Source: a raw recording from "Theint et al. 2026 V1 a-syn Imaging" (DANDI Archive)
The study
Lewy body dementias involve alpha-synuclein aggregates in cortical neurons and impaired visual perception. Thy1-jRGECO1a mice were injected in primary visual cortex (V1) with alpha-synuclein pre-formed fibrils, which seed aggregates, or a control solution, then imaged awake through a cranial window over the following months, to ask how this pathology affects spontaneous and visually evoked activity.

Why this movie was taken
It is one of many recordings, not chosen for what it shows. Mouse 284, awake and head-fixed, faces a black screen 2 months after injection; which injection is not stated. Two-photon imaging of upper-layer V1; jRGECO1a brightens in neurons and their processes when they fire, and does not report aggregates. Left: fluorescence, fixed contrast. Right: same field, dF/F against each pixel's 30th percentile, black 0% to white +104%; faint flickering grain is photon noise. Pixels 1.1 µm. 150 frames, 0 to 59.6 s, 0.4 s apart, each averaging 4 raw 10 Hz frames; an excerpt (raw frames 306-905 of 3000). Frames are rigidly aligned and smoothed; motion in depth remains and bleaching is uncorrected. No stimulus events are given.

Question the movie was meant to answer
Which cells or processes, if any, change in brightness without patterned visual stimulation, when, where, and alone or together?

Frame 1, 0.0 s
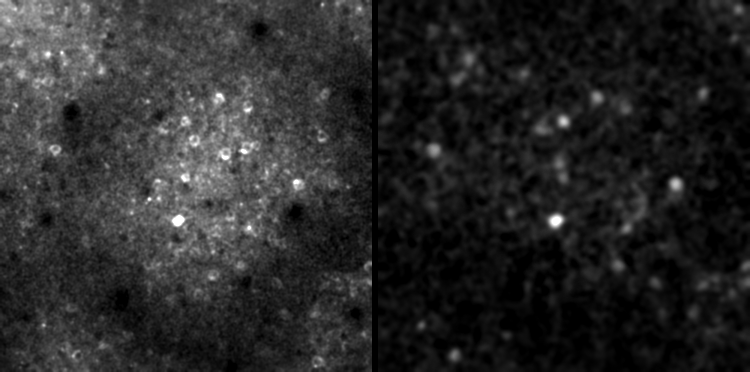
This is a patch of upper-layer visual cortex in an awake mouse, where Thy1-driven jRGECO1a marks mostly excitatory pyramidal neurons. When such a neuron spikes, calcium enters through voltage-gated channels and binds the sensor, which brightens within tens of milliseconds and fades over roughly a second as calcium is pumped out. Many somata appear as rings because the sensor carries a nuclear export signal [PMC6181368]. The haze between them is neuropil, the mixed dendrites and axons, and the round dark gaps are probably penetrating blood vessels. With a black screen, firing should come mainly from recurrent cortical input, thalamic drive and behavioural state. The experiment asks whether alpha-synuclein seeding alters that spontaneous activity; this animal's injection is unknown, and aggregates are invisible here.

The network is active in about ten scattered somata. One in the central cluster stands at the top of the dF/F range, consistent with a recent burst, while others are moderately above their own baselines and most labelled cells are quiet. The neuropil is about 7% above its own baseline across the field, so a mild shared drive may already be present. The brightest soma lacks a dark nucleus, which might reflect strong calcium loading or sensor filling the nucleus; its later decay will help to tell. One frame cannot show whether these cells began firing together.

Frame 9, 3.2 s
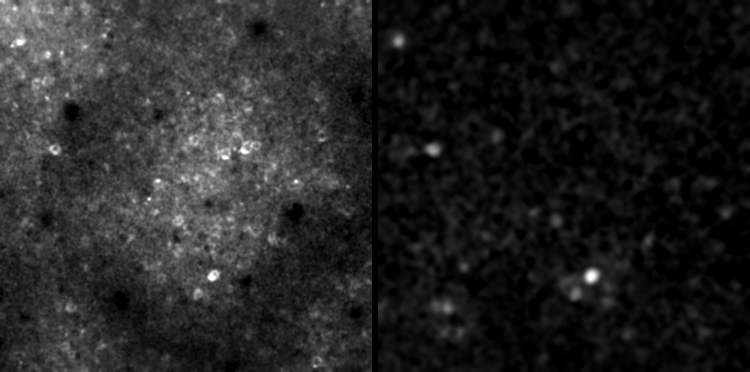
A few neurons keep firing while the neuropil is modestly raised, about 10 to 12% at 0.4 to 0.8 s and 9% near 2 s, before falling to 4% by 3.2 s. A weak shared drive therefore probably accompanies the individual bursts. The brightest soma from the start dims by 1.2 s, rises again at 1.6 s, then falls close to baseline by 3.2 s, consistent with repeated bursts followed by calcium clearance. Its dimming favours strong calcium loading over a permanently overfilled cell, though nuclear sensor is not excluded.

The isolated soma to its left peaks at 1.6 s, drops at 2.0 s and peaks again at 2.4 to 2.8 s without a matching rise in the first cell, so their coupling is loose at best. A central soma that is bright at rest is moderately active from 1.6 s and reaches the top of the range at 2.4 s, so its high resting signal does not prevent firing. By 3.2 s a soma below the central cluster has brightened abruptly, with a weaker neighbour; a diffuse patch nearby at 2.8 s may be local neuropil or out-of-focus cells.

The cells peak at different times, so local recurrent input or each cell's own excitability probably decides which ones spike under the common drive.

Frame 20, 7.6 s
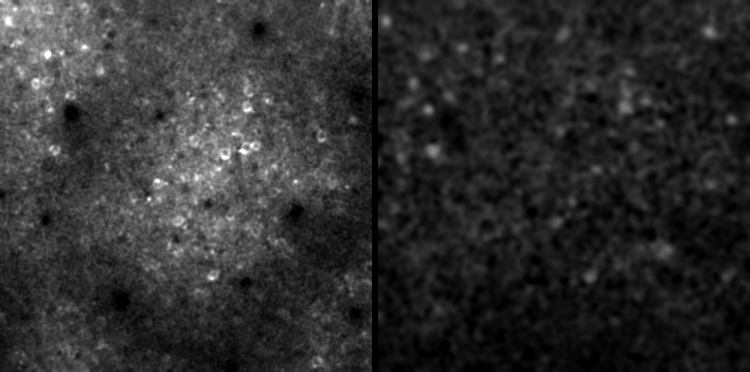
The network shifts from isolated firing towards weaker but more widespread activity. Up to 6.0 s, individual neurons take turns. The soma below the central cluster dims after 3.2 s. The isolated soma to the left fades by 4.0 s, peaks almost alone at 4.8 s and is back near baseline by 5.6 s, while several separated cells on the opposite side brighten. Neuropil rises about 8% for a single 0.4 s sample at 5.2 s. One of the opposite-side cells is still bright at 6.0 s, consistent with continued spiking or slow calcium clearance.

From 6.4 s, and more clearly at 7.6 s, the neuropil brightens across the whole field to about 12% above baseline, slightly more in the upper part, and many somata rise slightly, including the isolated one. This matches the level of the opening second, so the broad drive waxes and wanes rather than appearing for the first time. Shared synaptic or axonal input is likely, perhaps from a change in arousal or movement. The resting pattern of rings and vessels does not change with the rise, which makes motion in depth a weak explanation. Whether the rise persists will show how long the input lasts.

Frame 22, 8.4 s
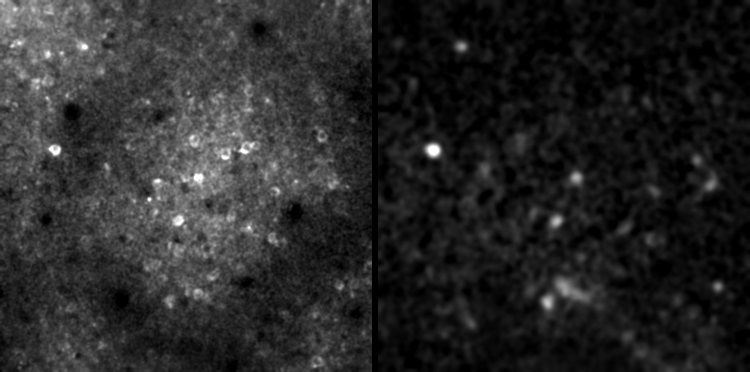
The broad rise weakens but does not vanish: by 8.0 s the neuropil has fallen from about 12% to 7% above baseline and stays there, while a few neurons become strongly active. The isolated soma to the left climbs steadily from 7.6 s to the top of the dF/F range at 8.4 s. It has peaked repeatedly before, so a new burst with calcium building up over successive spikes is likely. Two somata in the central cluster rise over the same 0.8 s, one of them the cell that was brightest at the start. They may share input with the isolated soma, though one coincidence cannot show coupling.

Below the cluster, a compact soma and an elongated patch brighten from 8.0 s, possibly adjoining cells or a process. Some faint rings change in raw fluorescence, but the resting structure of the field as a whole stays the same between 7.6 and 8.4 s. Real firing is therefore the better explanation for these rises, and the 7.6 s rise still reads as shared input.

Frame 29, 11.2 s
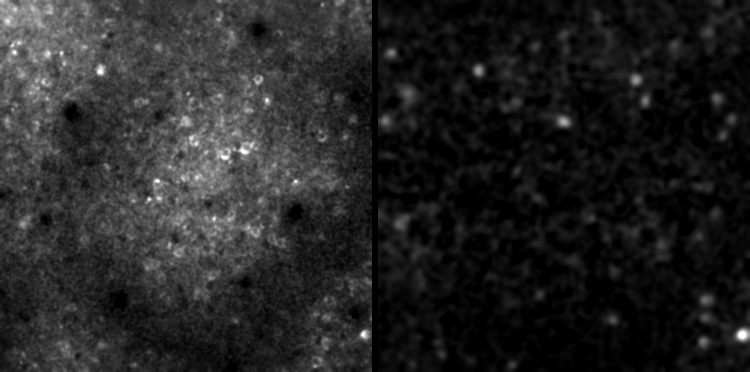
The network recruits its largest group so far, with about a dozen somata clearly active at 9.2 s, concentrated near the large vessel gap on the right, each on its own time course. One soma rises by 8.8 s, peaks at 9.2 s, halves by 9.6 s and fires again at 10.0 s. Its neighbour just above the vessel brightens later and stays high through 10.4 s, while a third, further out, peaks at 9.2 s and declines slowly. The central soma also peaks at 9.2 s. The neuropil is raised with them, about 10% at 8.8 s and 7% at 9.2 s, so a mild field-wide drive plus local input with different spike trains in each cell is plausible.

By 10.8 s the group has nearly vanished, and by 11.2 s other somata stand out in the upper field and lower right. The central soma declines through 10.8 s to its faint resting level, and the isolated left soma halves between 8.4 and 8.8 s and again by 9.2 s. Such falls fit sensor decay: published half-decay times for jRGECO1a in V1 are roughly 0.1 to 0.4 s [PMC6181368, PMC4846379]. The resting structure is unchanged between 10.8 and 11.2 s, so this turnover is probably real.

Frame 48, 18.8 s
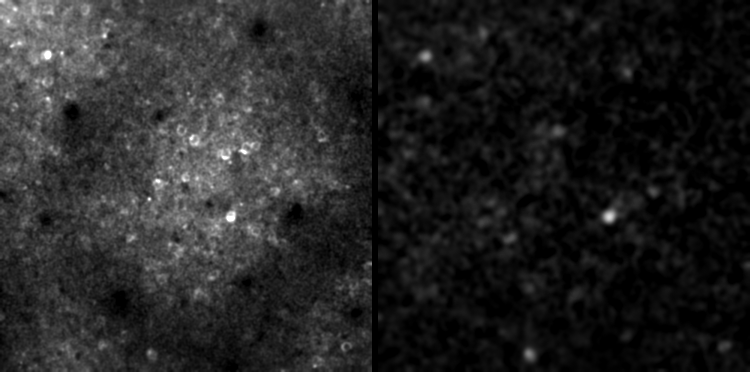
The network passes through a lull and then becomes active again, with some of the same neurons taking part more than once. At 12.4 s a soma just below the right vessel gap and two on the left side of the central cluster are bright. By 13.6 s all three have faded and a different soma to their left stands out; one of the two then fires again at 14.0 s. Activity is lowest at 14.4 to 15.2 s, with neuropil at or slightly below baseline and the soma below the vessel only weakly bright at 15.2 s.

By 16.4 s neuropil rises modestly, most in a diffuse patch at upper right, and several separated somata brighten with it. The strongest firing comes at 17.2 to 17.6 s, when a soma on the far left edge reaches the top of the range, the isolated left soma rises with it at 17.2 s, and one of the 12.4 s cluster cells returns at 17.6 s. A soma below the cluster's centre is moderate at 16.4 s, dark at 17.6 s and brightest in the field at 18.8 s, consistent with separate bursts.

Shared input probably raises excitability while each cell spikes on its own schedule. The resting structure stays the same from 11.2 to 18.8 s, so depth motion is unlikely to explain these changes.

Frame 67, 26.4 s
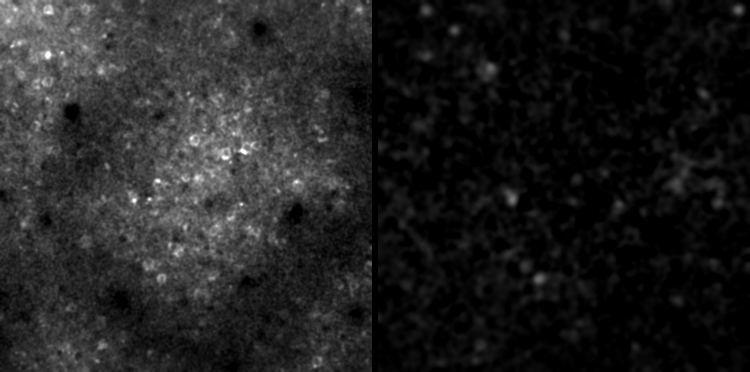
Activity stays sparse and passes from group to group, with some cells returning. At 20.0 s the soma that dominated at 18.8 s has dimmed, while three adjoining somata at the lower left of the cluster rise, one strongly, along with a weak row toward the right vessel. A distant upper-left soma is at the top of the range. Neuropil stays low, so shared local input to the trio is plausible, but the samples cannot show whether they fired synchronously.

The central soma that is bright at rest bursts at 20.8 s. By 21.2 s the trio is quiet and a soma bordering the upper-left vessel is brightest; it falls by about two thirds within 0.4 s, then holds a smaller signal at 22.0 to 22.4 s, which fits a burst followed by a few further spikes. The distant upper-left soma returns at 24.0 s. One of the trio bursts alone at 24.8 s and stays moderately active until 26.4 s without its strongest partner, so any shared drive does not bind them.

At 26.0 s neuropil rises about 7% across the whole field for a single sample with few somata joining, probably a brief shared synaptic or axonal input. By 26.4 s only weak somata and a diffuse patch above the right vessel remain.

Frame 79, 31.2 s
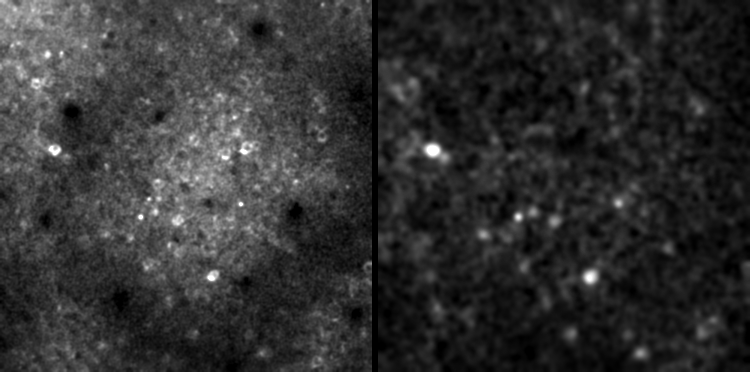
The network stays sparse until 30.8 s, then brightens broadly. Several upper-left somata rise weakly at 27.2 s. By 28.0 s one is at the top of the dF/F range, with a weaker neighbour and a few distant cells above the right vessel gap. This soma is a ring beforehand, looks filled at its peak and is dimmer by 28.8 s, so a bursting cell can hide its dark nucleus through strong calcium signal, helped by display saturation. A soma at the cluster's lower left peaks at 28.8 s, is moderate at 29.6 s and gone by 30.4 s, a graded fall that fits calcium clearance, and an upper-left soma bursts alone at 29.2 s.

At 31.2 s neuropil jumps about 13% across the whole field within 0.4 s, more than in any earlier rise. The isolated left soma, which lies just below the upper-left vessel and burst repeatedly in the first 8.4 s, is again very bright, as is the soma below the cluster that fired at 3.2 s. Shared, perhaps arousal-related, input could explain this. However, some central ring somata vanish and a thin process appears, and the resting structure changes abruptly, so the tissue probably also moved in depth.

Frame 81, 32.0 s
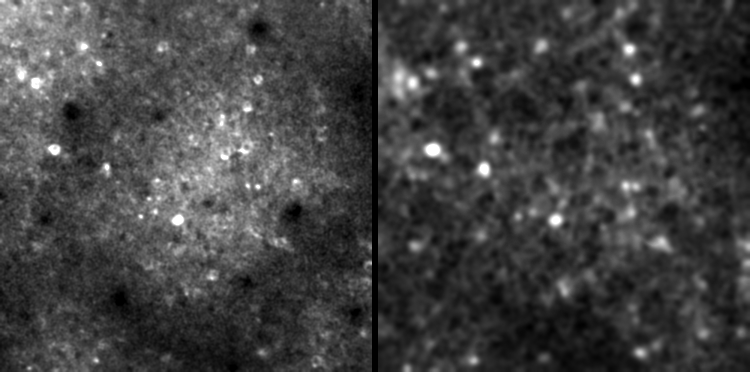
The network now recruits many neurons almost together, the most widespread activity so far. It builds on the 31.2 s rise, which has not faded: neuropil is still about 11% above baseline at 31.6 s, when the soma below the upper-left vessel stays very bright, an upper-left soma flares and the one below the cluster weakens, falling to under half its peak by 32.0 s. Then, within 0.4 s, roughly 30 somata stand out from their surroundings, mostly in the upper and central field, and neuropil doubles to about 24% above baseline. It rises in every part of the field, the bottom included, where the dF/F display damps dim tissue.

The brightest soma of the opening seconds, at the cluster's lower left, is a moderately bright ring at 31.2 and 31.6 s and a filled bright disc at 32.0 s. Because it was already in focus, real firing is the best explanation there. Shared cortical or arousal-related input probably drives the group. The tissue is also most displaced in depth from here on, and only about a third of the bright somata have a ring that is visible at rest, so the others may partly be cells brought into focus.

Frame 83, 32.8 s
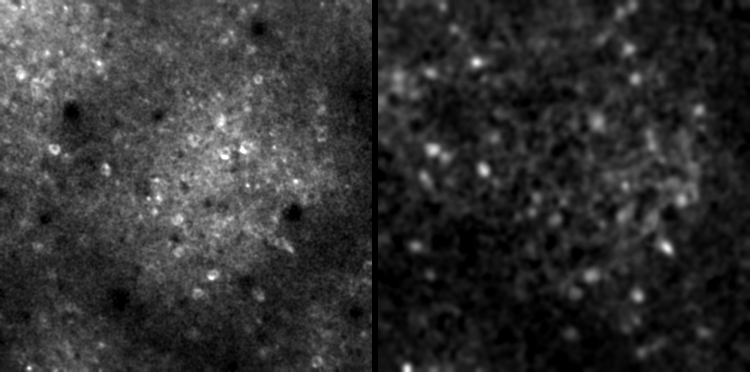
The recruitment is brief: within 0.8 s most of the participating neurons are clearing calcium, and neuropil falls from about 24% to 14% above baseline. The soma at the cluster's lower left goes from a filled disc at 32.0 s to a dimmer one at 32.4 s and a ring at 32.8 s. This stepwise fall, with the cell still visible, supports a real burst whose calcium signal masked the dark nucleus. The soma below the upper-left vessel stays very bright until 32.4 s, then also becomes a ring, so it probably spiked longer, and the soma below the cluster brightens again at 32.4 s. Shared input therefore seems to have ended without stopping every cell at once.

Neuropil remains patchily raised beside the right vessel, and an elongated structure below it, perhaps a dendrite or a soma with its process, has brightened steadily since 31.2 s and is now at its strongest. The tissue is still displaced from its usual depth, but its structure is about as steady from 32.0 to 32.8 s as in quiet periods. Real decline in activity, rather than further motion, therefore best explains the falling neuropil, and local activity beside the vessel is plausible.

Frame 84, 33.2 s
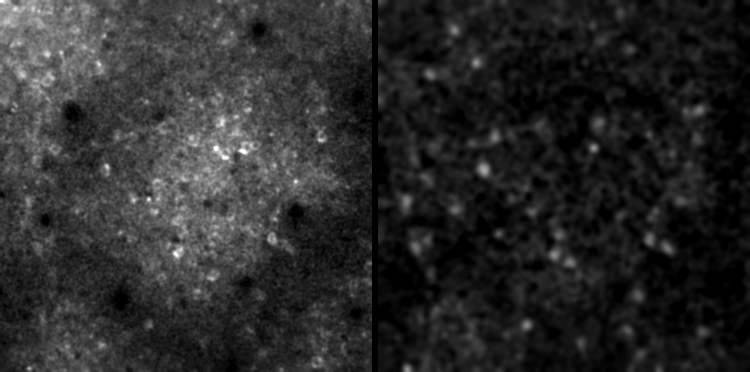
The network returns toward sparse activity as the shared event fades. Neuropil falls to about 9% above baseline, most steeply beside the right vessel, and the elongated structure below it loses half its signal within 0.4 s but keeps its shape, which fits calcium clearance after a brief input. The soma below the upper-left vessel drops to a faint ring that is still present, so clearance alone can explain its fall. The soma to the left of the central cluster is only slightly dimmer, so its calcium is probably clearing more slowly or it is still spiking.

Much of the remaining turnover is probably a depth shift, because the resting structure changes more here than between most successive frames. The rings below the cluster fade, a new ring appears beside the elongated structure and small vessel-like gaps sharpen. The brighter pair of somata at the cluster's lower edge and the compact spot near its centre therefore cannot be read confidently as new firing. The neuropil drop may also be partly focus, so it does not time the end of the shared input precisely.

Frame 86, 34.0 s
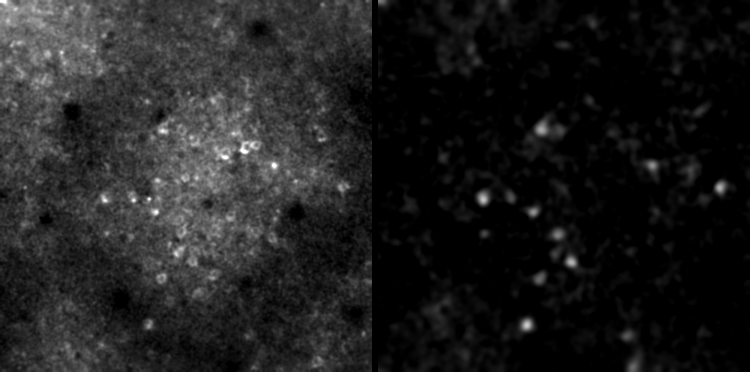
The network settles further: neuropil holds near 8% at 33.6 s and then falls to baseline across the field by 34.0 s, so some residual signal from the shared event was probably still present at 33.2 s. Against this quieter background, a string of somata along the left and lower edge of the central cluster stands out, joined by 34.0 s by scattered cells beyond it.

These cells do not follow one time course. A soma well below the cluster, distinct from the one bright at 31.2 s, and another on its lower edge peak at 33.6 s and then dim, which fits brief bursts, while the leftmost cell of the string and a pair at the cluster's upper left are strong or still rising at 34.0 s.

Joint firing is not secure, however. Between 32.8 and 33.6 s the resting structure keeps changing and several sharp rings appear where little was visible before, so a depth shift probably contributes to the string. From 33.6 to 34.0 s the structure is steady, so the neuropil drop in that step is probably a real fall in activity. The soma left of the cluster at 33.2 s loses most of its signal within 0.4 s, weakening my reading of slow clearance or continued spiking there.

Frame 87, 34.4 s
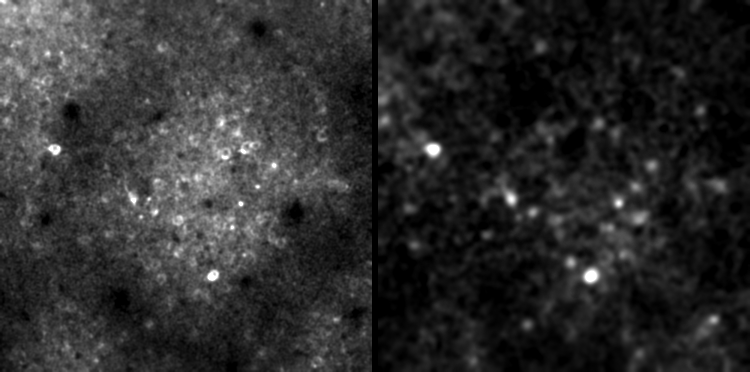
Two widely separated neurons become very bright within 0.4 s while neuropil rises about 8% across the field, most clearly between the central cluster and the right vessel. Both have fired before: the soma at the cluster's lower right is the one below the cluster that was bright at 3.2 and 31.2 s, and the other is the soma below the upper-left vessel. The first was a faint ring at 34.0 s and is now a filled soma at the top of the dF/F range, so a burst is likely there. The second rises from its faint resting level to far above its ring of 32.8 s, so it is probably firing too.

A depth shift clearly contributes. The leftmost cell of the string fades sharply, other string cells weaken, small spots appear, and a soma with a thin process, perhaps a dendrite, brightens. The resting structure is closer to that at 31.2 s than to that at 34.0 s measured against the same moment, so the tissue has probably returned to a similar depth. That weakens shared input as the explanation for both moments, and further weakens my reading of the 34.0 s string as joint firing.

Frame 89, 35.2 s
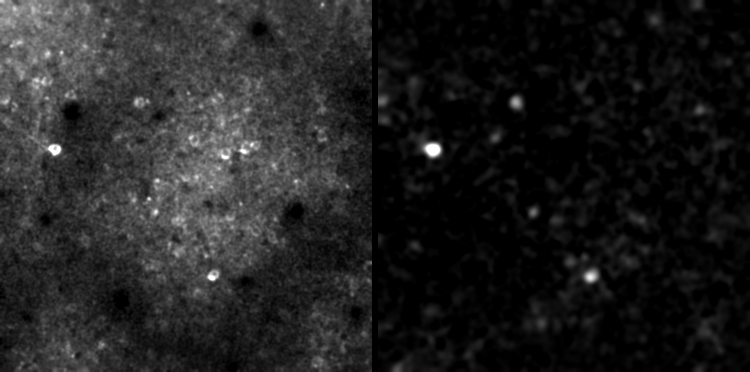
Activity narrows to a few neurons as neuropil falls across the field, nearly to baseline by 35.2 s. The soma at the cluster's lower right stays very bright at 34.8 s, then dims with its ring still in focus. This fits calcium clearance after a burst and supports the firing I inferred at 34.4 s.

The soma below the upper-left vessel remains at the top of the range while its surroundings change, so sustained or repeated spiking is now more convincing than focus alone. Fine lines beside it by 35.2 s are possibly dendrites coming into focus, as they show little dF/F.

Two somata at the far left edge peak at 34.8 s, while a ring between that vessel and the cluster strengthens until 35.2 s, so these cells share no single time course. The soma with the thin process and the small spots fade together, so a depth shift probably contributes to this turnover and to the neuropil drop.

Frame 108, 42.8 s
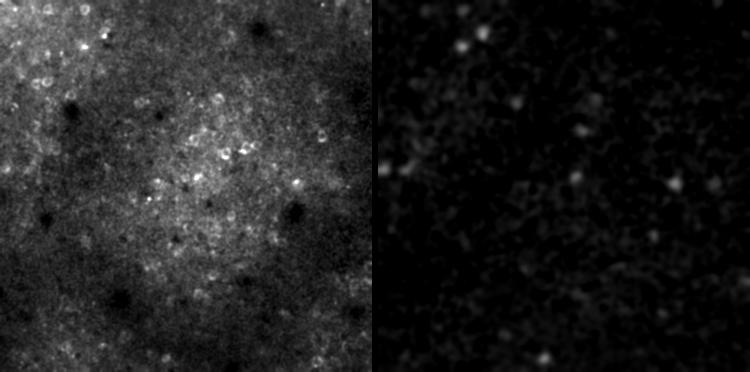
The network drops into its quietest state so far, then returns to weak firing broken by brief single-cell bursts. At 36.4 to 36.8 s neuropil falls 8 to 10% below its usual baseline across the whole field. The central rings stay sharp, so reduced synaptic and axonal activity is plausible, though a dimming this uniform could partly come from a small depth or light change.

The soma below the upper-left vessel halves in each sample from 35.6 s and is near baseline by 36.8 s, which supports calcium clearance after sustained firing; a small second rise at 37.6 to 38.0 s suggests a few further spikes.

A soma at the cluster's lower left and one at the lower-right edge burst at 38.4 s. Two cluster somata rise modestly at 39.2 s, one a ring before, during and after, so brief spiking is likely. Neuropil recovers slightly, mostly in the upper right at 40.4 s, and left-edge cells follow at 41.6 s. At 42.0 s a soma just right of the upper-left vessel goes from baseline to near the top of the range, with three weaker cells elsewhere, while neuropil stays low. By 42.8 s separated cells at upper left, in the cluster and above the right vessel are moderately active. The common drive is probably weak, with cells responding at different times.

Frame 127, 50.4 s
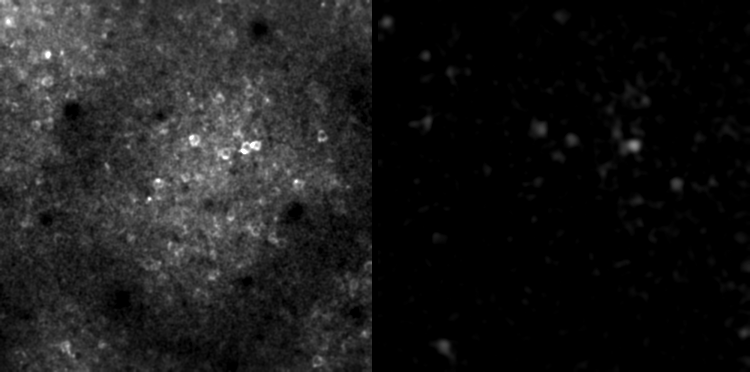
The network stays sparse for most of this period and then recruits a compact group near its end. At 44.0 s a few cluster somata rise, including a central ring and a cell below them that peaks at the top of the range at 44.4 s; it is moderate at 45.2 s and nearly gone by 46.4 s, a graded fall that fits calcium clearance.

Neuropil rises from 46.4 s, first in the upper field, reaches about 7% at 46.8 to 47.2 s and has gone by 47.6 s, consistent with brief shared input. The soma above the right vessel is brightest at 46.4 s. It was moderate at 42.8 s and dark at 44.0 s, so separate bursts are likely.

At 50.0 s at least six somata in the cluster and above the right vessel brighten together within 0.4 s, two of them to the top of the range, including the central ring and that vessel-side cell. Neuropil rises about 7% around them but little in the lower left. By 50.4 s most have lost half or more of their signal and neuropil is below baseline, so only the pair on the cluster's right still stands out. Most of these cells were visible rings beforehand, and their structure does not shift, so this is a secure joint event, probably driven by brief local input.

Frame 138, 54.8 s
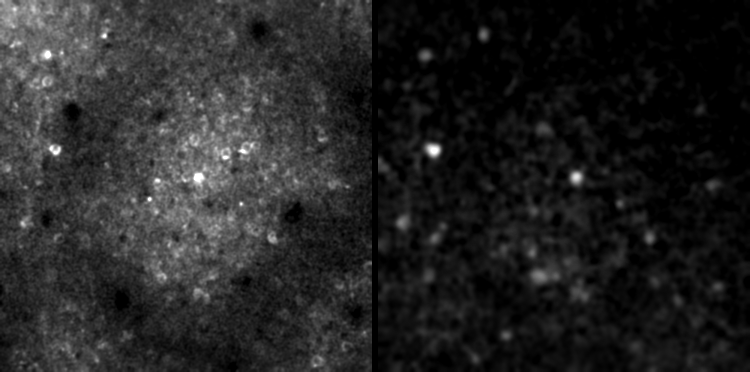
The network falls nearly silent, then a few neurons fire at different times. By 51.2 s the pair that brightened at 50.4 s loses its dF/F while both rings stay visible, which fits calcium clearance. Neuropil is also minimal, about 8% below its usual baseline across the field. It recovers only slightly and unsteadily afterward.

A ring-shaped soma to the right of the cluster, already in focus, is very bright at 52.8 s, moderate at 53.2 s and nearly back to its resting ring by 54.0 s. This is probably an individual burst, as no comparable signal rises with it.

From 54.4 s the soma below the upper-left vessel climbs, and at 54.8 s it and the central soma that was active at 8.4 to 10.4 s become very bright, with weaker cells and neuropil rising mainly in the left and lower field. Both outshine their surroundings, so firing is likely. A few rings change nearby, but the resting structure shifts only slightly, far less than at 31 to 35 s. Because the vessel-side soma also burst repeatedly in the first 8.4 s and at 17.2 s without such shifts, its firing is not tied to tissue motion.

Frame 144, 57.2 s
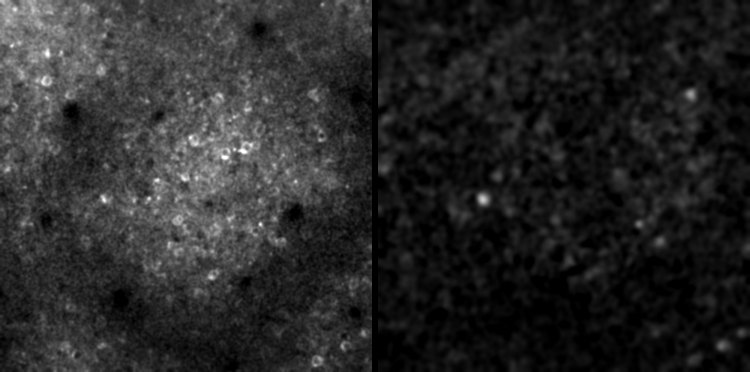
The network briefly extends the 54.8 s episode, then falls nearly silent and begins to recover. By 55.2 s neuropil rises further, to about 7% and most at lower right, and new somata brighten at the cluster's upper right, below it and beside the right vessel. The vessel-side and central somata stay bright, then lose about half their signal by 55.6 s, as the upper-right one loses a third. This supports bursts followed by calcium clearance. The vessel-side soma's ring is still faintly visible at 56.0 s, at its usual resting level, so its fade needs no tissue motion.

Activity then passes singly between cells: a left-edge soma flares only at 56.0 s, and one of two neighbours left of the cluster rises at 56.4 s. By 56.8 s activity is almost absent. At 57.2 s the other neighbour is brightest, and neuropil rises to about 8%, most in the upper and right field, suggesting returning shared input. The resting structure does not change with this rise, so depth motion is unlikely to explain it.

